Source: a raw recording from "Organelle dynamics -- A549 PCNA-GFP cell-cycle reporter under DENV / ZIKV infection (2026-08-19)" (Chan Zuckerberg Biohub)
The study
Live A549 human lung adenocarcinoma cells, endogenously tagged with PCNA-GFP, were left uninfected (well B2) or infected with dengue (B3) or Zika virus (B4) at MOI 5, with 25 fields filmed per condition. Cells were seeded at 70,000 per well and imaged in 3D on the mantis correlative label-free and light-sheet microscope.

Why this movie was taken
It is one of many fields in a collection recording organelle and cell-cycle behaviour under infection; it was not chosen for what it shows and may be uneventful. Condition: dengue, MOI 5. Left: PCNA fluorescence (white), a reporter of S-phase DNA replication foci. Right: label-free phase of the same field, one plane. No channel reports which cells are infected. 67 frames, 30 min apart, 5 to 38 h after infection; 0.227 µm per pixel. Fluorescence is a projection that may not span the cells' whole depth, shown at fixed contrast with gamma 0.55; the brightest parts can saturate. Bleaching, drift and focus are uncorrected. Fields of one well can overlap, so they are not independent replicates.

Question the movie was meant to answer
No specific question is stated for this field; in general, how do the PCNA signal, cell-cycle state and cell appearance behave over time in a dengue-exposed culture, to be compared with uninfected and Zika-exposed wells?

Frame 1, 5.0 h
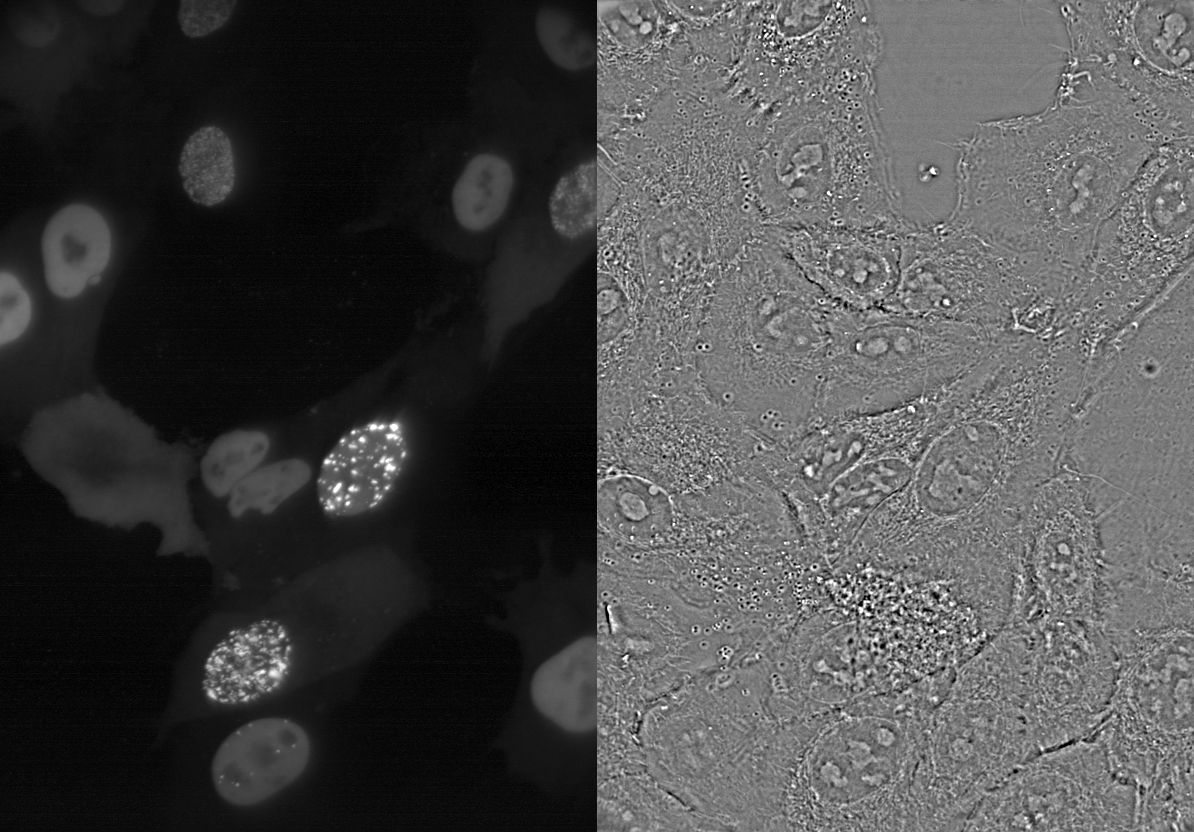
These A549 lung carcinoma cells carry GFP on their own PCNA, the sliding clamp that rings DNA and tethers polymerase during replication. In G1 and G2, PCNA spreads through the nucleoplasm and spares the nucleoli. In S phase it gathers at replication sites, typically fine and numerous early, then fewer and coarser as late-replicating heterochromatin is copied. Dengue replicates its RNA on ER membranes in the cytoplasm, so any effect on the nuclear cycle would probably be indirect, and no marker identifies infected cells.

At 5 h the culture is asynchronous and still making DNA. One nucleus in the upper field has a fine speckle suggesting early S; a lower one is packed with foci, probably mid S; its brighter neighbour has large, separate clusters typical of late S. The lowest has only a few dots on a diffuse background, so it may be entering or finishing S. Two small, touching, diffuse nuclei could be recent G1 daughters. One flat cell holds PCNA throughout its cytoplasm with a dimmer centre, for reasons unclear.

Several phase-visible nuclei with clear nucleoli lack detectable PCNA, so tagging or expression is uneven. The cells are spread and attached, and one vesicle-rich cytoplasm is not by itself evidence of infection.

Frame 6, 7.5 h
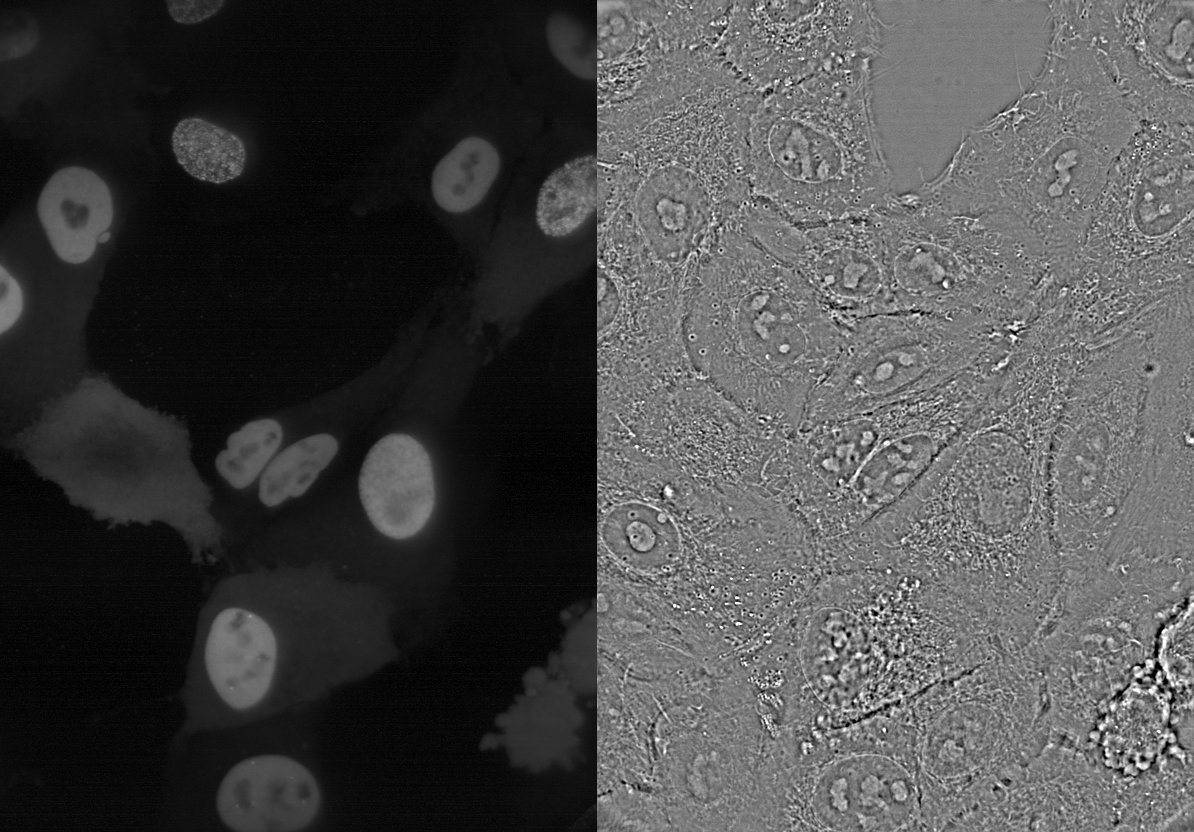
Three nuclei finish DNA replication in this interval. The cell with large late-S clusters loses nearly all of them between 5.0 and 5.5 h, keeping a few peripheral dots for another hour or more. Its lower neighbour coarsens at 5.5 h, drops to scattered dots by 6.0 h and is diffuse by 7.5 h, so it was later in S than the "mid" I suggested. The lowest nucleus loses its dots too, so it was finishing S, not entering. Probably the clamps are unloaded as the last forks finish, returning PCNA to the nucleoplasm for G2. The first nucleus is now finely mottled with less distinct nucleoli, possibly early chromatin condensation. The upper speckled nucleus is still replicating.

At the right edge, near the lower corner, a cell with diffuse nuclear PCNA enters mitosis. By 7.0 h it is a smooth sphere filled with PCNA, crossed by a faint dark bar that is probably the metaphase plate, and by 7.5 h two blebbing bodies lie in its place. Blebbing daughters are therefore much likelier than apoptosis, which respreading would settle. None of this identifies a dengue effect.

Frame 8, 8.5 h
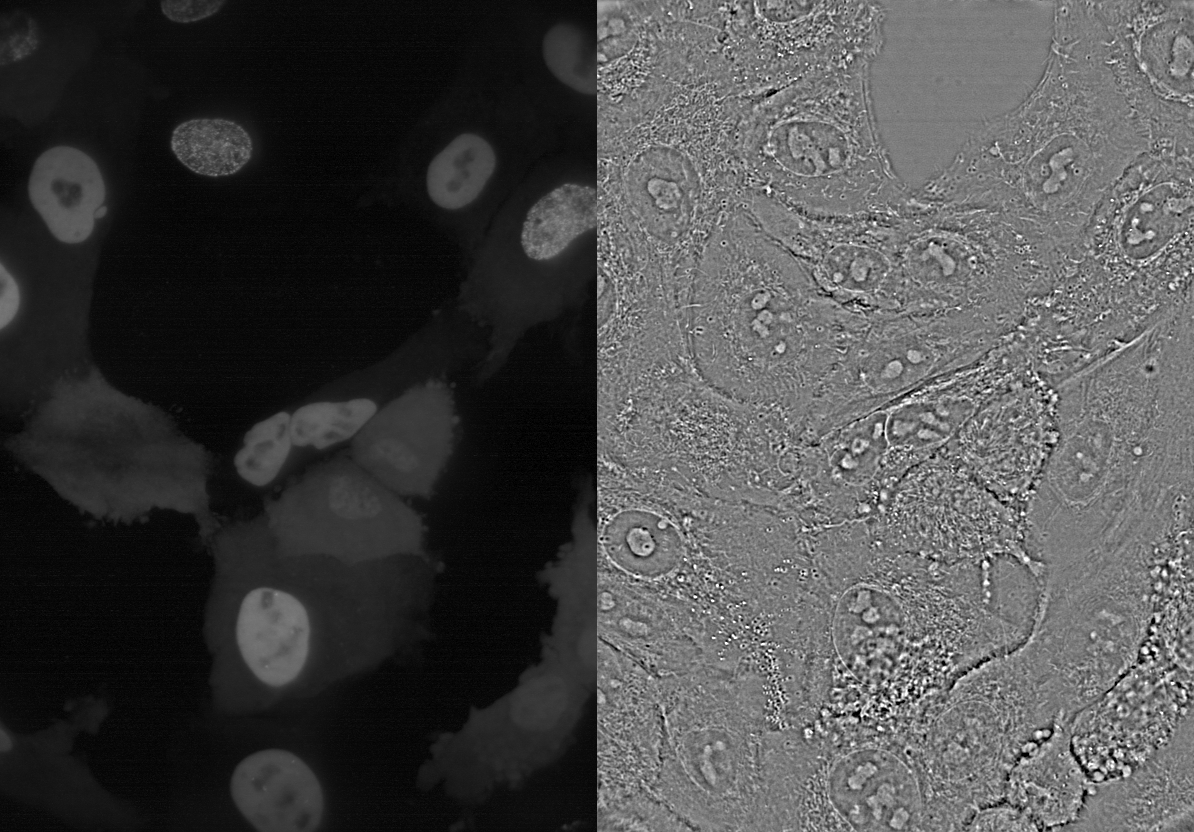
The cell that finished late S goes through mitosis within an hour, supporting the earlier suggestion of chromatin condensation. At 7.5 h PCNA is still nuclear and mottled. By 8.0 h the cell has rounded, its nuclear envelope has evidently broken down and PCNA fills the cytoplasm, excluded from a dark bar that is probably the metaphase plate seen edge-on. By 8.5 h two daughters are flattening side by side, each with a small nucleus slightly brighter than its cytoplasm, so envelopes have re-formed and PCNA import has probably begun. Most late-S foci had gone by 5.5 h, so this G2 was only about 2 h.

The blebbing cell at the right edge also respreads and regains a faint nucleus, which settles that it divided. The flat cell keeps its cytoplasmic PCNA and dim centre after 3.5 h, so recent mitosis is a poor explanation there. The upper speckled nucleus is still replicating. Exposure to dengue has not prevented these divisions, though whether these cells are infected is unknown.

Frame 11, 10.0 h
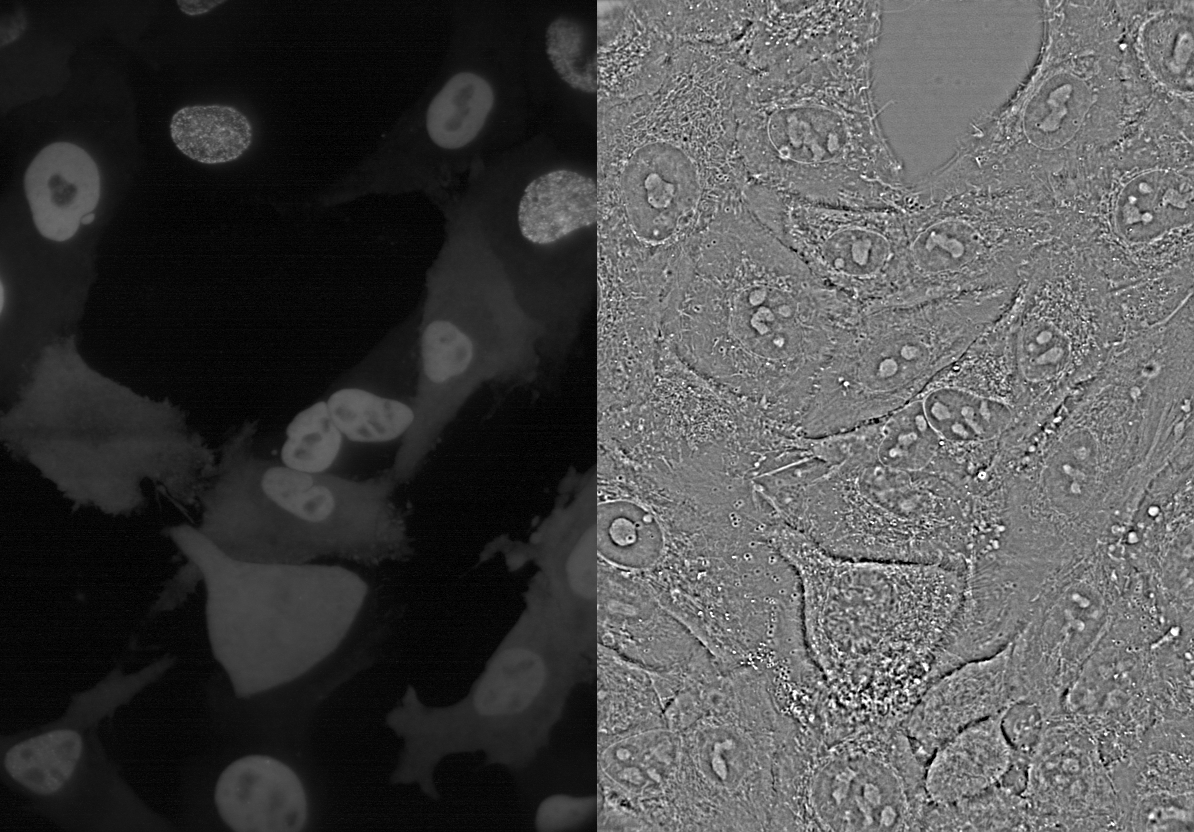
A second cell enters mitosis: the lower neighbour, which finished S by 7.5 h. Its nucleus is intact with clear nucleoli at 9.5 h, but by 10.0 h PCNA fills the whole cell evenly, the nuclear outline is gone and the cell is retracting from its spread margins. Its nuclear envelope has evidently broken down, probably putting it in prometaphase since no plate is visible. With few foci left after 6.0 h, its G2 lasted roughly 2–4 h.

The earlier pair moves into G1. Both daughters steadily concentrate PCNA in growing nuclei where dark nucleoli reappear, as expected from continued import, and one migrates away. The respreading lower-right cell also regains nuclear PCNA.

The nucleus at the upper-right corner changes from diffuse to speckled between 8.5 and 9.0 h, probably entering S, while the upper speckled nucleus keeps replicating. In phase, a cell without detectable PCNA rounds up at 9.5 h and two apposed bodies follow, probably another division.

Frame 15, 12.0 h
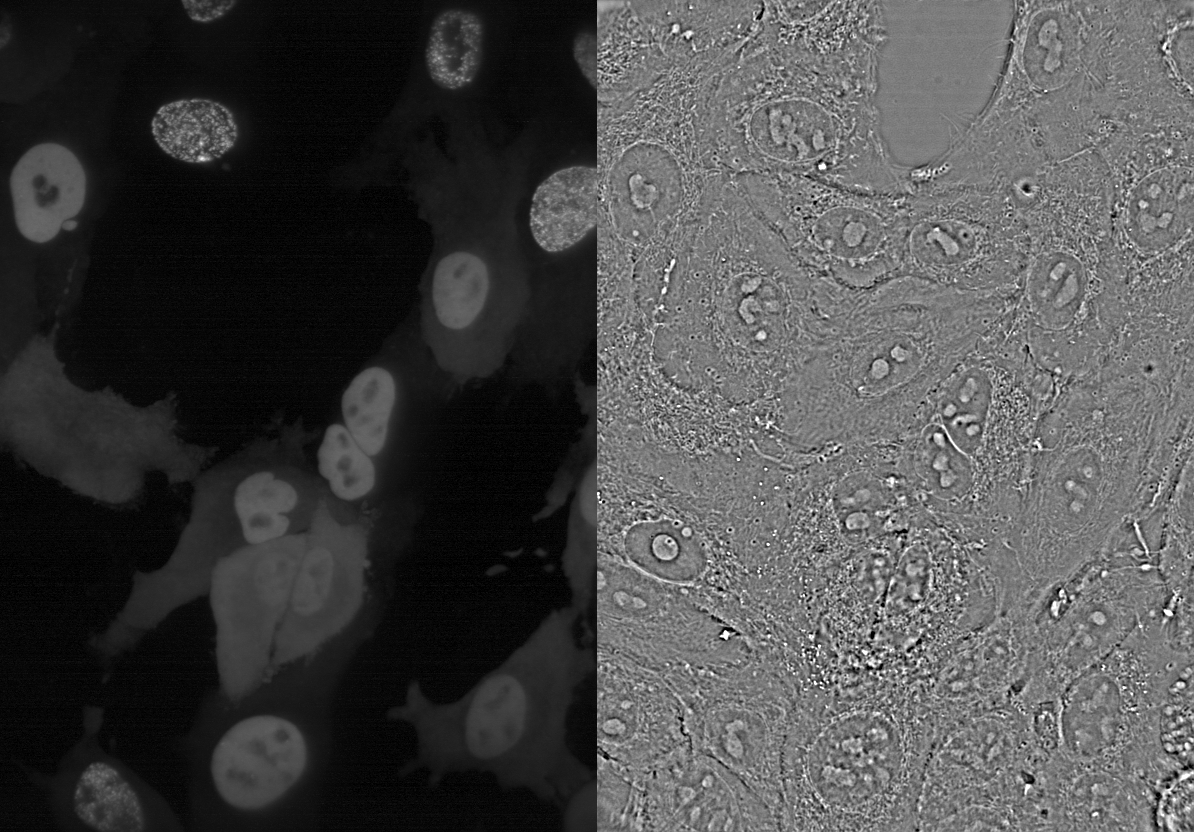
The second mitotic cell completes division and starts rebuilding nuclei. It is fully round by 10.5 h, consistent with prometaphase or metaphase, and by 11.0 h two daughters press against a straight shared border. PCNA still fills both evenly, then a faint nucleus appears in one at 11.5 h and in the other by 12.0 h. The lag may be real or just overlap in the projection. Re-import of PCNA through the new envelopes is probably just beginning. The earlier daughters carry on into G1, one with a deeply indented nucleus.

Two other cells start S phase. The lower-left nucleus goes from diffuse to speckled between 10.0 and 10.5 h, and the nucleus beside the cell-free gap does so between 11.5 and 12.0 h, so PCNA loads at many origins within one frame interval. The upper speckled nucleus, replicating for at least 7 h, now has coarser foci, suggesting progress toward mid S. The phase-only dividing cell flattens again, supporting division. Cycling therefore continues in this dengue-exposed field.

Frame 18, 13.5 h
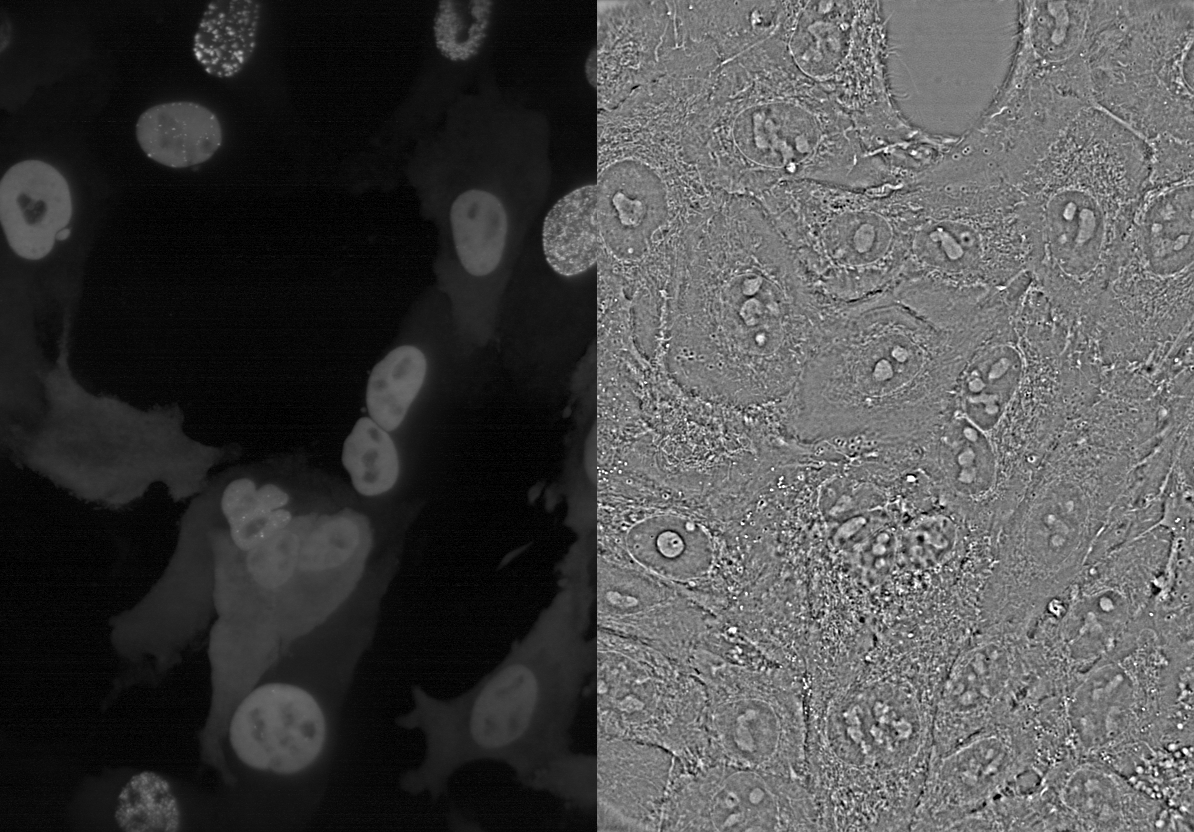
The upper speckled nucleus finishes S phase. Its PCNA foci coarsen through 12.5 h into large, bright clusters at 13.0 h, many at the nuclear rim, and by 13.5 h nearly all are gone, leaving small dots on a diffuse background. Late-replicating heterochromatin was probably being copied last, then most clamps were unloaded within one frame interval. The cell has replicated for at least 8 h, and it was already nearer late S at 12.0 h than the "mid S" I suggested.

The deeply indented daughter from the 8.0 h mitosis gains a few sharp dots at 13.5 h. It may be starting S after about 5 h of G1, but one frame cannot exclude other PCNA-containing foci, such as repair sites. The newer daughters slowly concentrate PCNA in enlarging nuclei, though their cytoplasm remains bright, consistent with continuing import in early G1.

The right-edge and lower-left nuclei and the one beside the gap keep replicating. The touching pair stays diffuse, so it has shown no S-phase pattern since 5 h.

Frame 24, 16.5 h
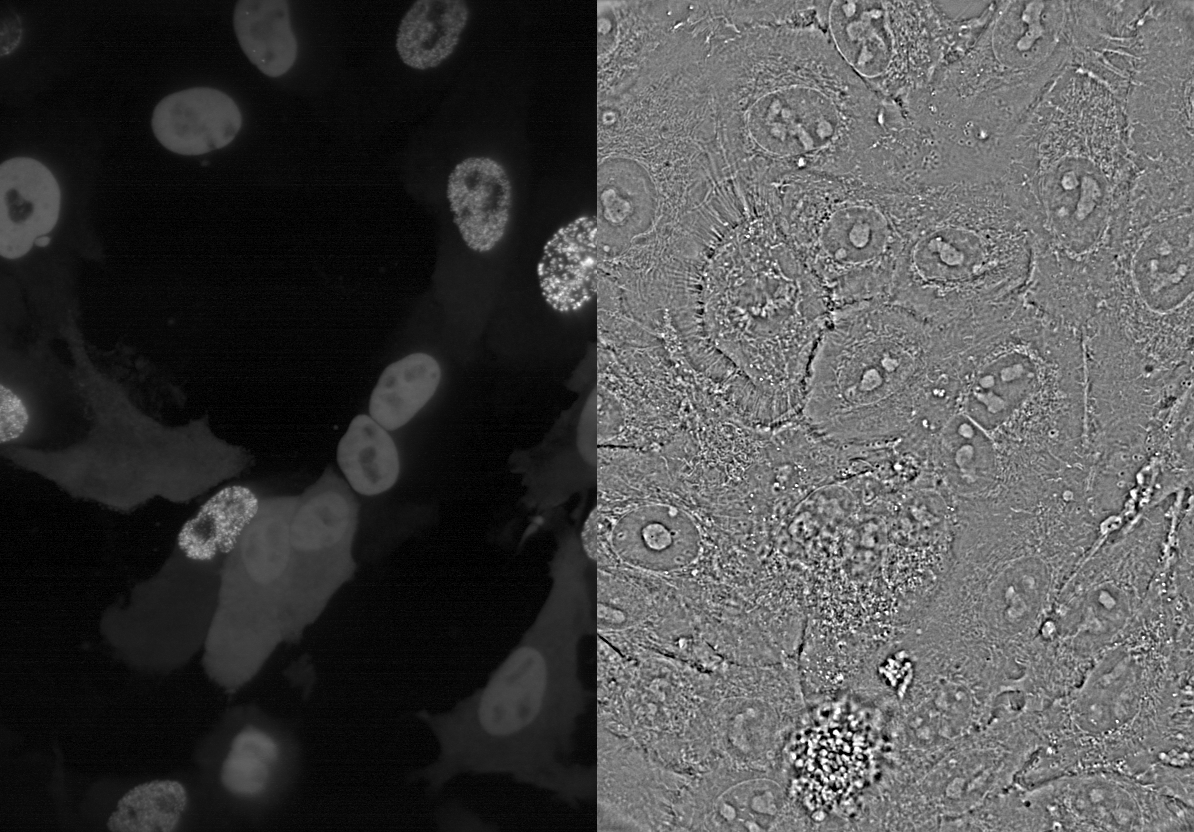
Both daughters of the 8.0 h mitosis start copying DNA almost together. The deeply indented one was indeed entering S at 13.5 h: its few dots multiply by 14.0 h and it is densely speckled by 15.0 h. Its sister, which had migrated to the upper right, shows a few dots at 14.0 h and dense speckle by 14.5 h. Both G1 phases lasted about 5.5 h, which suggests shared inherited timing. A coarsely dotted nucleus at the upper edge instead keeps only sparse dots at 14.0 h and is diffuse by 14.5 h, finishing S. The right-edge nucleus's coarser clusters suggest later S.

The large lower nucleus is intact at 15.5 h, but by 16.0 h the cell is a rounded, granular, blebbing body with PCNA in a shrunken, condensed mass. In mitosis PCNA fills the cell, so death, probably apoptosis, is likelier. This nucleus had lost its last S-phase dots by about 7 h, so it waited some 9 h without dividing, far longer than the 2–4 h of its neighbours. Its cause of death is unknown; no marker links it to dengue.

PCNA-negative cells keep dividing. One at the lower left draws in at 15.5 h and has spread again by 16.5 h, probably a division. A large one in the upper left has lost its nuclear outline and holds a dense band at 16.5 h, so it is in mitosis.

The newer daughters' nuclei remain weakly enriched 5.5 h after division, so delayed import alone now seems a poorer explanation.

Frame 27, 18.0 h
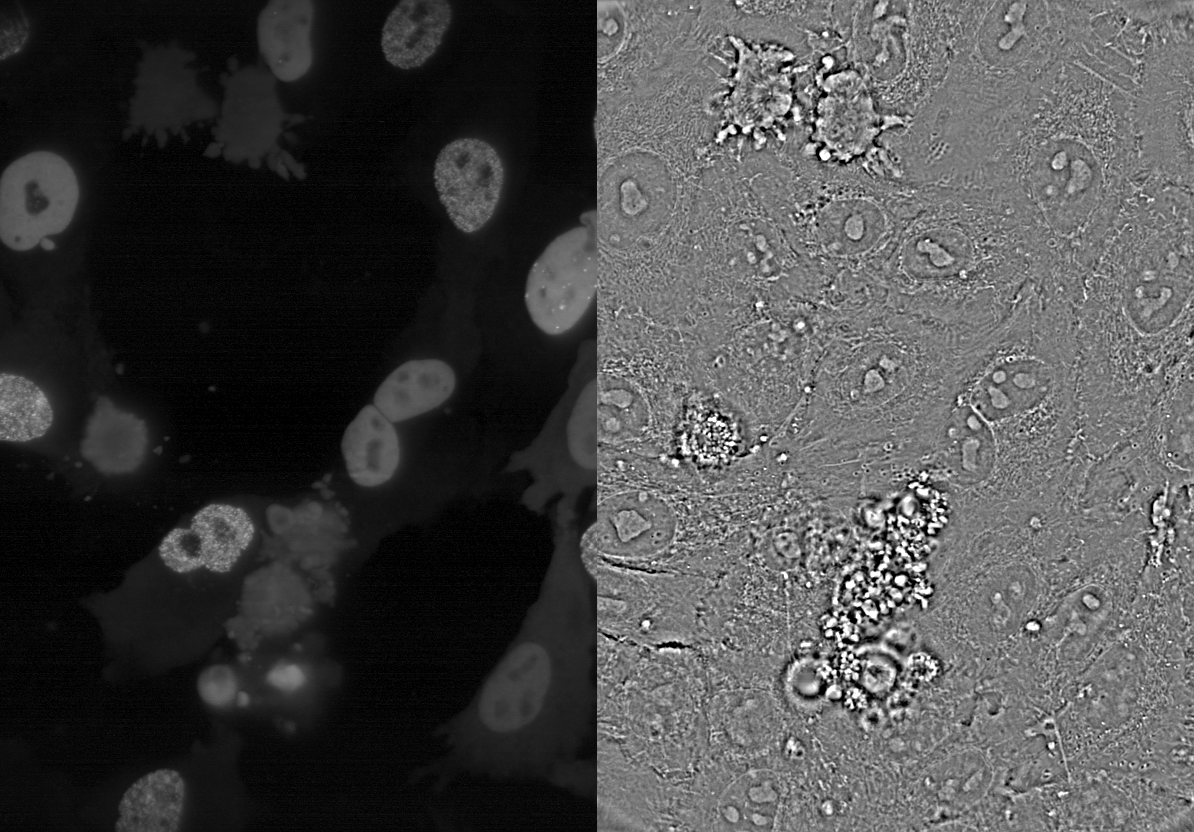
Death spreads beyond the first dying cell, now breaking into PCNA-containing fragments, which supports apoptosis. The newer sister cells collapse almost together, going from spread at 16.5 h to retracted, granular and blebbing at 17.0 h. They are unlikely to be dividing only 6 h after their own division, and such synchrony suggests a shared, perhaps inherited, state. Their persistently weak nuclear PCNA may have been an early sign of trouble. The flat cell with cytoplasmic PCNA retracts by 17.5 h and is a small granular body surrounded by debris at 18.0 h, so it is probably dying too. Dengue, neighbouring death or imaging stress could contribute; no marker separates them.

Cycling continues alongside. The large PCNA-negative cell that held a dense band at 16.5 h is split by a cleft at 17.0 h, and at 17.5 h two nuclei with fresh nucleoli lie in its place, so it divided while barely rounding. The upper nucleus that finished S at 13.5 h loses its outline as its cell rounds by 17.5 h, and two blebbing daughters follow at 18.0 h, giving a G2 of roughly 3.5–4 h. The right-edge nucleus keeps large late-S clusters through 17.5 h, then unloads nearly all its PCNA by 18.0 h. It was already speckled at 5 h, so its S phase lasted at least 12.5 h.

